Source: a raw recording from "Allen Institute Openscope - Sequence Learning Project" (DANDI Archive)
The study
Head-fixed mice on a running wheel passively watch three 2 s greyscale natural movie clips (A, B, C) while two-photon microscopy images four visual cortical areas at two depths each. Random-order sessions precede and follow training with A-B-C repeated. The study asks whether cortical neurons come to predict a learned sequence, and whether several areas do so.

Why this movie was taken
One of many recordings, not chosen for its content. It shows the random-order block after 500 A-B-C repeats, 58 min into the session; one earlier training session is on record. Awake female mouse 688426, 146 days, Cux2-CreERT2;Camk2a-tTA;Ai93; V1, 267 µm deep. GCaMP6f in upper-layer excitatory neurons brightens with firing. Left: fluorescence; right: same field as dF/F against each pixel's clip median, 0 to +83%; speckle is noise. 1.2 µm pixels; 142 frames over 59.32 s, about 0.42 s each (4 raw frames averaged), smoothed, motion-corrected. Onsets (s): C -1.2, B 0.8, C 2.8, B 4.8, 6.8, grey 8.8, C 10.8, A 12.8, 14.8, 16.8, grey 18.8, C 20.8, grey 22.8, 24.8, A 26.8, grey 28.8, B 30.8, C 32.8, grey 34.8, C 36.8, A 38.8, B 40.9, 42.9, grey 44.9, A 46.9, C 48.9, B 50.9, C 52.9, grey 54.9, 56.9, 58.9. Running: mainly 0-3, 12-24, 30-42 and 54-59 s.

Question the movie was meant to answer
Which cells change brightness, when, and does this relate to clips, grey screen or running?

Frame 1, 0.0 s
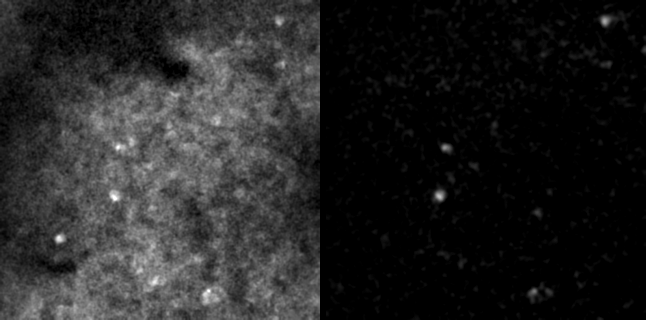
This is a patch of upper-layer V1 in an awake mouse, where excitatory pyramidal cells sit in a dense felt of dendrites and axons. Visual drive arriving through thalamus and layer 4, recurrent input from neighbours and feedback from higher areas sum in each cell. When it spikes, calcium enters and GCaMP6f brightens within a fraction of a second, then fades over roughly a second, so each frame reports recent firing rather than single spikes. Locomotion and arousal can change the gain of these responses. After training on A-B-C, shuffled clips and grey periods test whether cells follow the image itself, its learned order or behavioural state.

Clip C has been on for 1.2 s and the mouse is running. Firing is sparse, as is usual in layer 2/3: two neighbouring somata left of centre and one near the upper right corner stand clearly above their medians, with a weaker cluster near the lower edge. The bright soma at lower left has almost no dF/F, so it is near its own median; its brightness probably reflects high indicator content or sustained calcium. The diffuse glow is mostly neuropil, and the dark gaps are probably blood vessels or their shadows. With C and running overlapping, one frame cannot separate their influences.

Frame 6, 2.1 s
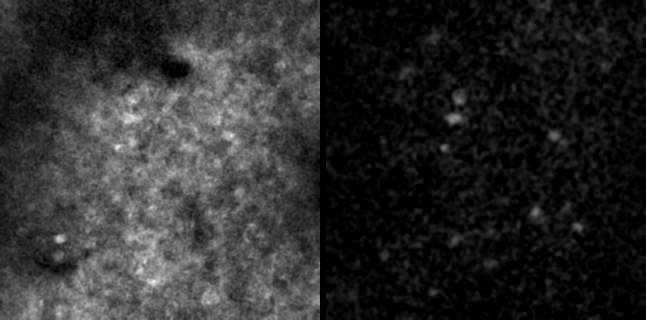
The active set turns over within about two seconds, as expected if sparse layer 2/3 cells each fire briefly to particular moments of a movie. The lower of the two neighbouring somata left of centre faded by 0.8 s, before a B response could have developed. The upper-right soma stayed active to about 0.8 s, then faded after B began.

Half a second into B, a cell at lower right lit up as an irregular, partly hollow outline, probably calcium in cytoplasm and proximal dendrites around an indicator-poor nucleus, and was dim again one frame later. The upper of the neighbouring pair fired again at 1.7 s, so it was active in both C and B. Two different somata above it are now rising together.

Running continued throughout, so it may set gain but cannot alone explain this turnover. Scene changes within B probably contribute, though spontaneous firing is possible without repeats. The bright lower-left soma stayed steady, supporting a high baseline.

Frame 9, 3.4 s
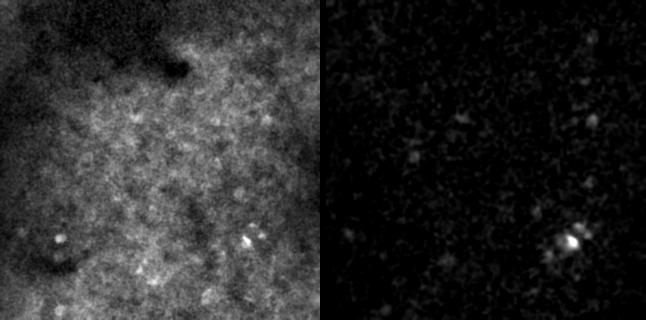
Activity passes to a new set of cells around the B-to-C switch, and the strongest firing gathers in a small patch at lower right. Late in B, the two somata that had been rising together hold through 2.5 s, then mostly fade. A soma on the upper right flares at 2.5 s, is dimmer at 2.9 s and gone by 3.4 s, as expected if a short burst ended and its calcium was cleared. A separate soma about 20 µm beside it is only then starting to light, 0.6 s into C.

In the lower-right patch, one cell already weakly active in B surges at 2.9 s with a second below it. By 3.4 s both have dimmed and a source between them is the brightest. The staggered peaks suggest separate neurons, perhaps neighbours with shared input.

C was only about 0.1 s old at 2.9 s, so those cells more likely reflect late B or its offset; the 3.4 s peak better fits a C response. B-to-C is a trained transition, so anticipation is possible, but running also ends near 3 s. Repeats must separate these.

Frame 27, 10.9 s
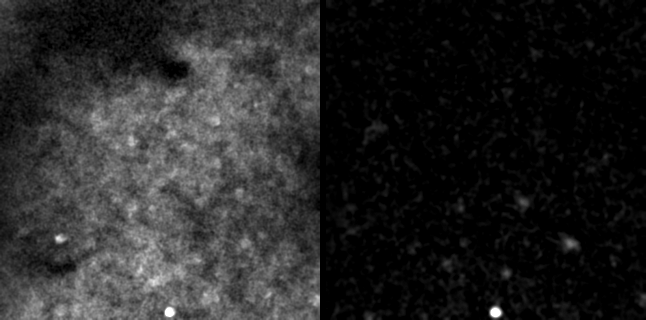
The clearest sign of image-locked firing so far comes from the lower of the two neighbouring somata left of centre. It fires from 1.0 s into C and peaks at 1.4 s, then is dark through both B clips; it was also active 1.2 s into the previous C. The mouse ran then and is still now, so running cannot explain the match.

A lower-right cell follows another course: it is faint late in C, very bright from 0.7 s into B, still bright through the repeated B, then fades over the grey screen. Such long brightness probably means renewed spiking across both B clips, then calcium clearance. Because this is the same site as the 3.4 s peak, it may respond to more than one clip.

The upper-right soma that began to light at 3.4 s is active through C, peaks 0.7 s into B and fires again 1.6 s into the repeat. It is a neighbour of the cell that flared late in the first B. A cell near the top fires late in C and remains bright in B.

Most of the field falls quiet under grey. A lower-edge soma is already at its peak 0.3 s before C, so its burst began under grey; anticipation cannot be tested here.

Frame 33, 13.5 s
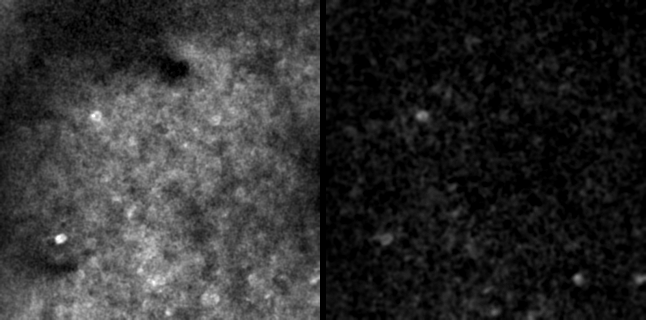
Firing broadens from a few cells to a scattered, shifting set as the mouse starts running near 12 s, consistent with locomotion and arousal raising cortical gain. The intense lower-edge soma is still near peak at 11.4 s, then fades almost to baseline by 13.5 s, as expected if one strong burst ended early in C and its calcium was then cleared. A soma at the upper left brightens 0.6 s into C, before running, so locomotion onset cannot explain it. The left-of-centre soma that fired in both earlier Cs stays silent in this one, so its response is not guaranteed.

From 12.2 s more somata appear, including one near the lower edge that peaks late in C and is gone soon after A begins. Diffuse fluorescence also rises, to about 5% above its median by 13.5 s, probably as neuropil activity; the fine texture of the tissue does not change, so brain movement in depth is unlikely. A ring-like soma at the upper left, to the right of the earlier one, first fires 0.7 s into A, fitting an image response. The bright lower-left soma now rises modestly too, so it is not perfectly steady. C-to-A and running onset overlap, so repeats must separate them.

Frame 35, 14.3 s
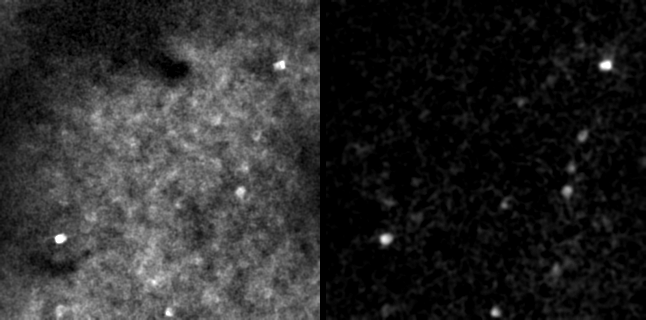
The bright lower-left pyramidal cell fires a strong burst about 1.1 s into clip A. From a weak rise at 13.5 s it jumps to the top of the dF/F scale at 13.9 s, when a thin process beside it also lights up, probably a proximal dendrite filled with calcium by back-propagating spikes. By 14.3 s the process has almost gone and the soma is dimmer but still bright, as expected if thin dendrites clear calcium faster. The modest rise I noted earlier was probably the start of this burst, in a cell that does combine high baseline with real firing.

Activity then passes to other neurons at 1.5 s into A: an upper-right soma flares within one frame, with a loose row of three weaker ones below it and another at the lower edge. The ring-like upper-left cell and the lower-right cells fade. Running continues, so scene content in A is a likely trigger; the tissue texture holds still across this turnover, which argues against movement in depth. The second A tests this.

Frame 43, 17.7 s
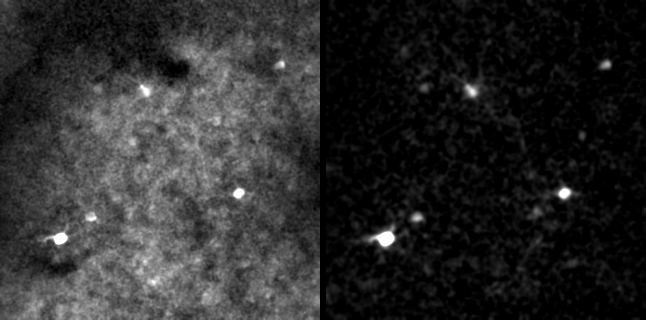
Clip A now repeats, and several neurons repeat with it, adding to the evidence for firing locked to movie content. The lower-left pyramidal cell, which peaked 1.1 s into the first A, dims by 14.7 s. It fires again by 0.8 s into the second, with a process lit through 1.2 s, and that process relights 0.9 s into the third. Its soma stays very bright in between, so calcium from successive bursts probably accumulates. The upper-right cell surges 1.5 s into the first A and again at 1.6 s into the second, fading in between.

The right-hand row repeats too. Its middle and lowest somata, lit 1.5 s into the first A, fire again at 1.6 s into the second; the lowest then saturates early in the third, so its phase is looser.

Running spans all three clips, so it may raise gain but hardly explains this timing; an internal rhythm near two seconds would look the same, because the clips run back to back.

Other cells are less reliable. The lower-edge soma peaks late in the first A without a visible repeat, an upper-left soma is strongest around the switch to the third A, and an upper soma with faint neurites newly appears there. Spontaneous activity or state probably varies their responses.

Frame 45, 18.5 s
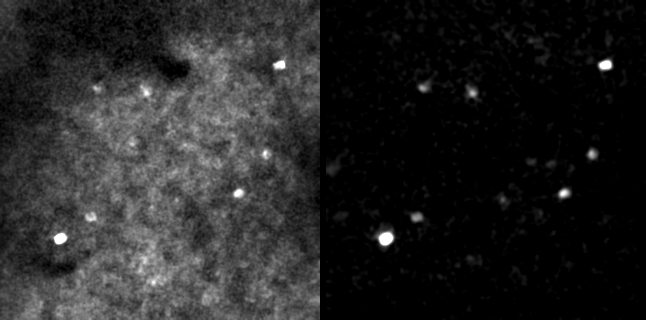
The upper-right pyramidal cell now fires at the same moment of clip A for the third time, fitting a neuron that follows movie content. It is dim 1.3 s into the clip and very bright at 1.7 s, matching its earlier surges at 1.5 and 1.6 s within the frame spacing. The first A followed C, the trained predecessor, whereas the other two followed A, so the timing does not require the learned order. All three came back to back during running, so running may be needed for its strength, and a rhythm near two seconds set inside the network is not excluded.

A soma in the right-hand row flares at 1.3 s and is already fading at 1.7 s, probably a brief burst with weaker locking to A. The row's lowest cell and the upper soma dim gradually, and the latter's faint neurites vanish, as expected when firing slows and calcium is cleared. The lower-left cell loses its lit process while its soma stays very bright, so its dendrite again clears first.

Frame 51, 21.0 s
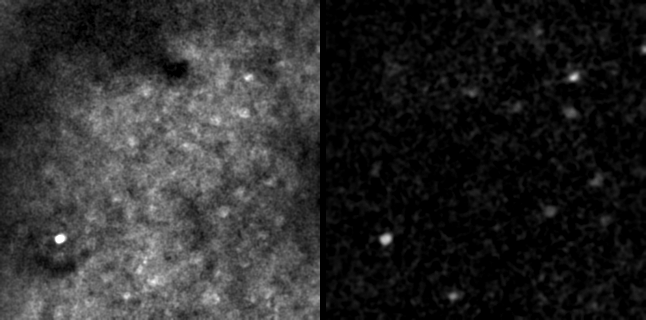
The A-driven activity collapses once the clip ends, even though the mouse keeps running, so locomotion alone does not sustain it. The upper-right cell is still intense 0.1 s into grey, drops by 19.4 s, holds at about half its peak to 20.2 s and is gone by 21.0 s, as expected when spiking dwindles and calcium is cleared. The right-hand row fades too. The lower-left cell dims far more slowly, keeping a strong signal into the next clip. A faint compact spot about 20 µm below its soma appears from 19.8 to 20.6 s with no lit bridge between them, so it is more likely a neighbouring cell than a dendrite.

Grey is not silent: the upper-left soma that peaked at the switch from A to A peaks again at the A-to-grey switch, so grey is not its trigger. A neighbour of the upper-right cell lights up 0.6 s later, possibly an offset response. A lower-edge soma fires at 20.2 s and fades as C begins, so C cannot have triggered it. At 21.0 s an upper-right neuron brightens, but it was already rising before C. Compared with the quieter stationary grey, running probably raises such spontaneous firing.

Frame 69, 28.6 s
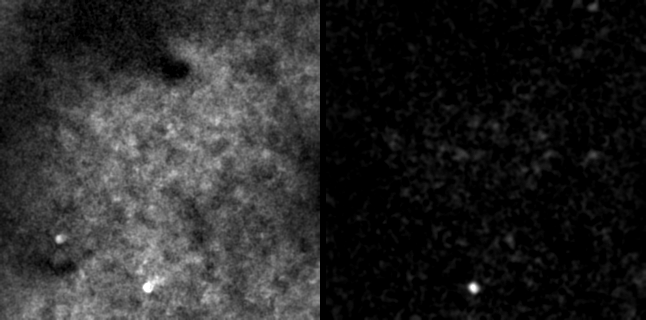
The A-preferring cells fail to respond when A returns with the mouse standing still, so this clip alone does not guarantee their firing. Through this A the lower-left soma stays near its median, and neither the upper-right cell nor the right-hand row lights, although all were active in the running repeats. Low arousal probably reduced their gain, as locomotion raises the responses of layer 2/3 excitatory cells in mouse V1 [PMC5030095], but this A also followed 4 s of grey. The tissue texture is the same at rest as during running, so a shift in depth is unlikely. Instead, a lower-edge pyramidal cell fires strongly late in A, perhaps spontaneously.

Before this, C drew firing late again: a lower-right soma was intense 1.5 s into C, a central soma that fired 1.6 s into the first C fired again at 1.5 s, and the left-of-centre C cell rose weakly at the same phase. Grey then held moderate activity. As running ended at 24.0 s, a spot just below the lower-left soma saturated while that soma stayed near its median, so it is a separate neighbour. Two somata, at left and right of centre, were lit at both 24.8 and 26.1 s, without clip or running.

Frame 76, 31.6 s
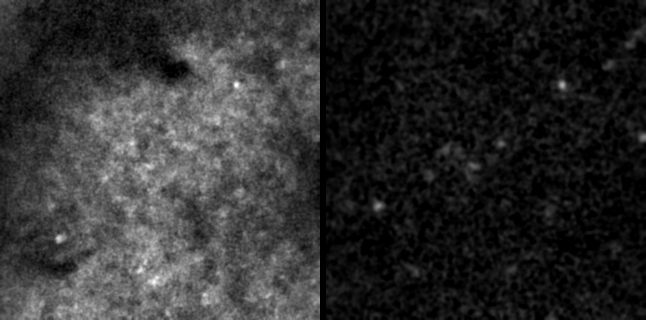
As the mouse starts running near 30 s, still under grey, a group of cells fires together, the clearest sign so far of activity tied to behavioural state rather than a clip. Before this, the lower-edge soma loses its calcium between 28.6 and 29.4 s and the field falls nearly silent, apart from a soma right of centre that may be responding to the end of A. By 30.3 s, at least four somata are lit near the top and right margins. One of them is the upper-right A-preferring cell, firing from 29.9 s with no movie on the screen, so its firing is not tied to A alone and running may matter as much. Arousal-linked neuromodulators probably depolarised these cells; running also raises excitatory activity under grey screens in other V1 recordings [PMC5030095]. The tissue texture holds, which argues against a shift in depth.

The group is staggered: a soma above the lower-left A-preferring cell first fires strongly at 30.7 s, around B onset, and stays bright at 31.1 s while most early cells dim. Its timing fits running better than a visual response to B. By 31.6 s an upper-right soma newly fires, 0.8 s into B, possibly to image content. The lower-right B-preferring cell is silent.

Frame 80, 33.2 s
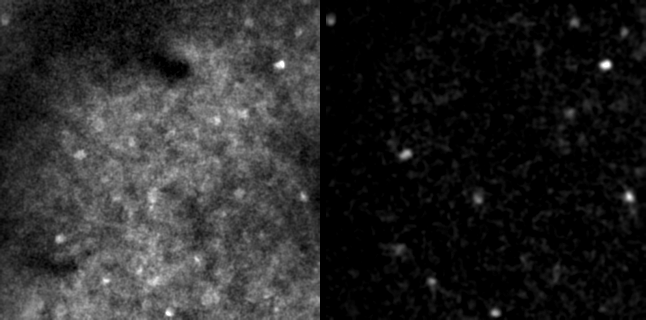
During running, activity passes through B as a relay of brief bursts, then recruits a largely new set around the switch to C. Diffuse fluorescence peaks at 32.0 s, about 6% above its median, probably from neuropil. The upper-right soma I linked to image content in B is fading by 32.0 s and gone by 32.4 s. A lower-right corner soma is lit only at 32.0 s, and no lower-right cell repeats the strong, sustained firing seen in the earlier Bs, so that B preference now looks less reliable.

The strongest burst comes from the upper-right A-preferring cell, absent at 32.4 s and saturating at 32.8 s, with two neighbours lit beside it. The last A ended four seconds ago and C was only just starting, so A cannot be the trigger; late B, the B-to-C switch or spontaneous firing during running fits better. It did not fire late in the earlier Bs, so anticipation of the trained B-to-C order has little support.

By 33.2 s the neighbours have dimmed while this soma stays bright. Other somata at the left, right margin and lower edge are now prominent, 0.4 s into C, probably including image responses.

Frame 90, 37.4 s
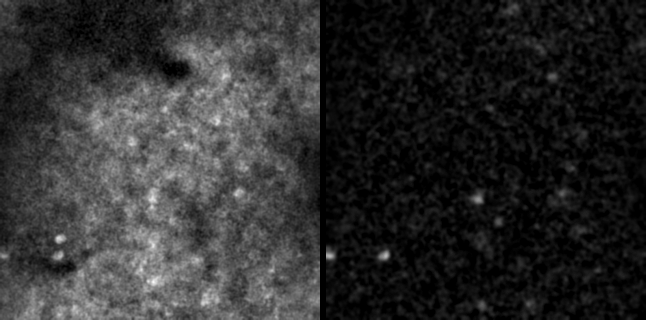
The set active around B-to-C proves short-lived, and C's return after grey does not bring it back. By 34.1 s, 1.3 s into C, the left, right-margin and lower-edge somata have faded or gone, while the upper-right A-preferring cell clears more slowly, probably after stronger firing. None is lit at 37.4 s, 0.6 s into the next C, so my reading of image responses in them at 33.2 s weakens. They may instead reflect late B, its offset or the trained B-to-C order; one comparison cannot separate these.

Later in the first C the central soma that fired 1.5 to 1.6 s into two earlier Cs lights again at 1.3 to 1.7 s, more weakly, which favours locking to late C. The left-of-centre C cell stays silent here.

Grey recruits two other somata right of centre 0.5 s after C ends, possibly an offset response. The field is nearly silent by 36.2 s despite running, so locomotion alone does not sustain firing.

The neighbour just below the lower-left A-preferring cell and a left-edge soma then brighten together. Both are faintly lit 0.2 s before C, so its onset did not start them. Another central soma is lit in both Cs, but it was already active in B and weakly before the second C.

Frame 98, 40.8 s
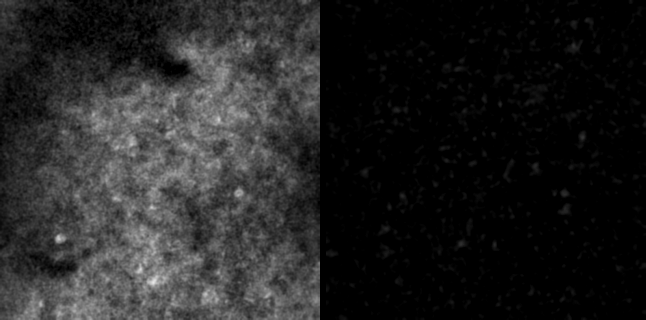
Part of the A-related group returns with clip A now that the mouse is running, while its two brightest members do not. The right-hand row fires: its lowest soma peaks 1.2 s into A, and all three are lit at 1.6 s, close to their phase in the first A, although the middle one was already active in C. The upper-right cell is unlit and the lower-left soma near its median throughout, even after C, the trained predecessor. Since the row stayed silent in the stationary A, its response may need running; adaptation or drift in excitability could explain the two failures.

A lower-edge pyramidal cell bursts with a lit process 1.1 s into C, dims, then bursts again 0.7 s into A, so it is not selective for one clip. The central soma fires strongly 1.5 to 1.9 s into C, as in three earlier Cs that B or grey followed, so it fits late C better than anticipation of A. The left-of-centre C cell also fires, 1.5 s in. By 39.1 s, 0.3 s into A, a scattered set is lit, possibly by A's onset, but most is gone by 39.5 s.

At 40.8 s the field falls nearly silent despite running. Diffuse fluorescence drops while tissue texture stays the same, so reduced neuropil activity is likelier than movement in depth.

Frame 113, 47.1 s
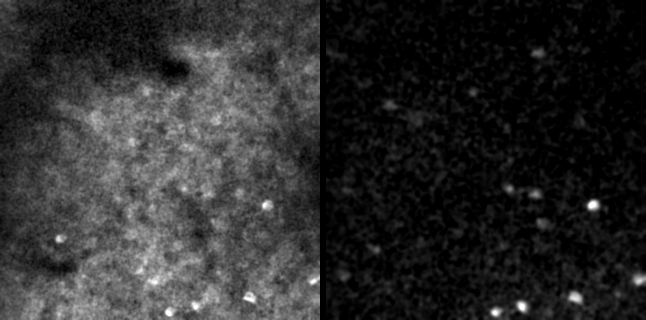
The local network goes from near silence to a shared burst while the screen is grey and the mouse stands still, so neither clip content nor running explains its start. The two preceding B clips recruit almost nothing: one soma on the right is lit 0.8 to 1.2 s into the first, and two weak one-frame signals appear in the second. The lower-right cell is silent in both, so its B preference weakens further.

A lower-right soma starts the burst at 45.9 s, 1.0 s into grey, and saturates by 46.3 s, when several scattered somata have joined it. One right of centre lights a short process, supporting real spiking. Shared recurrent input or a brief rise in arousal without running probably drove them; the tissue texture shows no jump large enough to suggest movement in depth as the cause.

By 47.1 s these two are dimming. One lower-edge soma, intense since 46.3 s, is joined by others along that edge, and background dF/F rises, probably neuropil activity. A is only 0.2 s old, so this may continue the grey burst or include an early onset response; the A-preferring cells cannot yet be judged.

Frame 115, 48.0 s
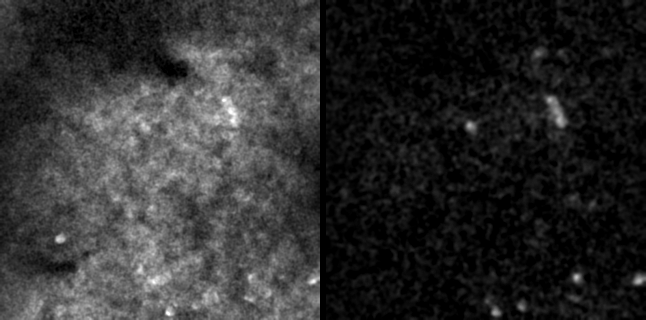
The shared burst that began under grey dies away as clip A plays, which supports my view that its lit cells mostly carried pre-clip firing into A. The brightest right-hand soma loses much of its signal by 47.5 s and is gone by 48.0 s, as expected if spiking had stopped and GCaMP6f calcium was clearing. The lower-edge somata fade more unevenly, while a right-margin soma outlasts them, probably after later spikes.

A new, smaller set replaces them 1.1 s into A: a central soma, a lower-right soma just above one that is fading, and an elongated upper-right structure, faint at 47.5 s. Its shape fits an oblique dendrite filled with calcium, from back-propagating or local spikes, though two adjoining somata are possible. With the mouse still, running cannot drive these changes; scene content may.

The lower-left A-preferring cell is near its median at the phase of its first A peak, so its failures now span rest and running. The upper-right cell's usual phase is still to come.

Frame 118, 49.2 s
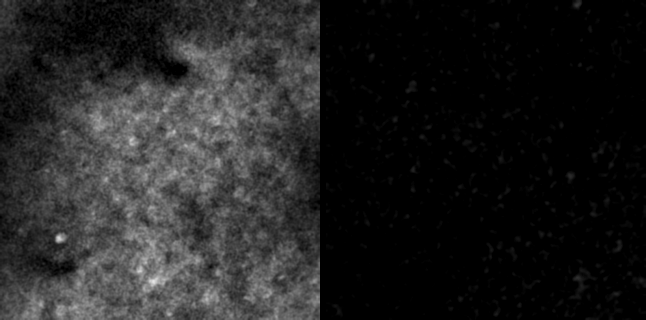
Clip A's late phase passes through a few brief, weak bursts without its earlier followers, then the local network falls nearly silent as C begins, all with the mouse still. The upper-right A-preferring cell stays dark through its usual phase, and the right-hand row stays dark too, as in the other stationary A. That fits running-dependent gain for the row, though the upper-right cell also failed during running.

The central soma is gone by 48.4 s, when an upper-left soma lights up and the right-hand soma of the grey burst relights, while the lower-edge and right-margin cells finish fading by 48.8 s. The elongated upper-right structure breaks into dimmer spots and is nearly gone by then. Fast clearance suits a thin dendrite, but the break-up also allows adjoining somata. A top-edge soma, separate from the A-preferring cell, rises 1.5 s into A and peaks at 1.9 s.

At 49.2 s, 0.3 s into C, diffuse fluorescence falls by about 6% across the field within one frame. The fine texture of the tissue is unchanged, so a drop in neuropil activity is likelier than movement in depth. A-to-C skips trained B, yet no early surprise response appears; a later one remains possible.

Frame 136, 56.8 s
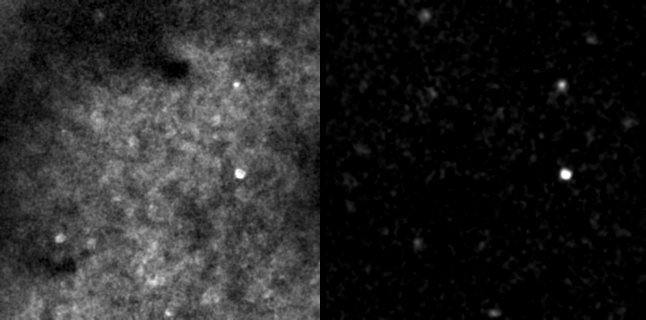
The network stays sparse through C and B while the mouse is still, yet C again draws late firing. At 50.1 s, 1.2 s into C, a central soma saturates and the left-of-centre C cell fires with it, now in a fifth C and at the same phase. The mouse stood still, so this response does not need running. A pair of spots then lights at the site of the elongated upper-right structure, which supports one recurring structure there. Scene content fits better than surprise at the untrained A-to-C order, since the C cell fired after other predecessors too.

These have mostly gone by 51.7 s, and only brief, weak signals cross B. Near silence at 53.0 s, just after the trained B-to-C switch, weakens anticipation. The lower-right cell that had seemed to prefer B then fires 0.5 s into C, close to its phase at 3.4 s, so it is not selective for B.

Running starts near 54 s, and a lower-right corner soma saturates at 54.7 s, late in C. Grey brings a loose row of right-hand somata at 55.5 s, possibly an offset response, replaced from 56.4 s by a saturating right-hand soma and then a weaker one above it. Arousal probably raised excitability, but such turnover still implies changing local input, and strong single-cell firing occurred at rest as well.

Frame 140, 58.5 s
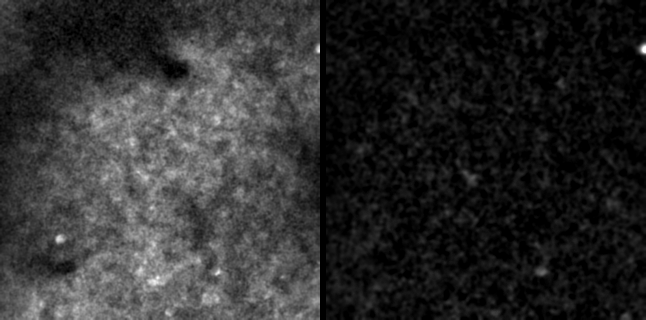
Under an unchanging grey screen, firing passes from one small set of neurons to a single strong cell while the mouse keeps running, so neither image content nor locomotion alone chooses which cells fire. The saturating right-hand soma dims sharply by 57.2 s and is gone by 58.1 s. The soma above it and a lower-edge soma fade over a similar period, as expected once spiking stops and calcium is cleared.

A soma at the upper-right margin, absent at 57.2 s, lights up at 57.6 s, saturates by 58.1 s and stays bright, probably through repeated spikes. Local recurrent input or spontaneous excitability may have selected it. A lateral shift bringing it into view is less likely, since neighbouring landmarks hold their places.

Otherwise only weak signals remain, so running does not sustain broad firing, and the strong burst I linked to arousal at 56.8 s was brief. The lower-left A-preferring cell stays near its median. The slight field-wide speckle at 58.5 s is probably noise.

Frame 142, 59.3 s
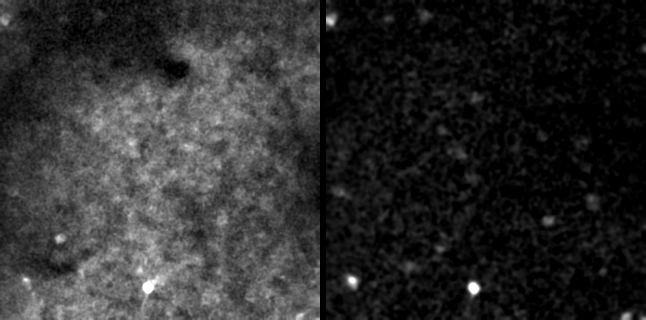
The network ends with another set of neurons firing under grey, with no image change at the moment they start beyond grey following grey. The recorded mean running speed is higher over these last seconds than just before, so a stop is not shown and stopping cannot be called the trigger. The upper-right margin soma is still lit at 58.9 s but nearly gone by 59.3 s, while a lower-right corner soma, strongest at 58.9 s, is already dimming. Within one frame, the lower-edge pyramidal cell that fired late in A at 28.6 s saturates with thin processes visible beside its soma, probably dendrites filled with calcium by back-propagating spikes. Somata near the lower-left and upper-left corners join it, with weaker cells scattered between.

This resembles the shared burst under stationary grey at 46.3 s, so recurrent input or a change in arousal probably drove it. Tissue texture changes little, which makes movement in depth an unlikely cause. The lower-left A-preferring cell stays near its median.

Across the clip, the best image-linked patterns are the left-of-centre soma that fired late in five of eight Cs and the right-hand row that fired in all four As seen while running. The upper-right cell's early A-locking did not last, and it later fired without A.

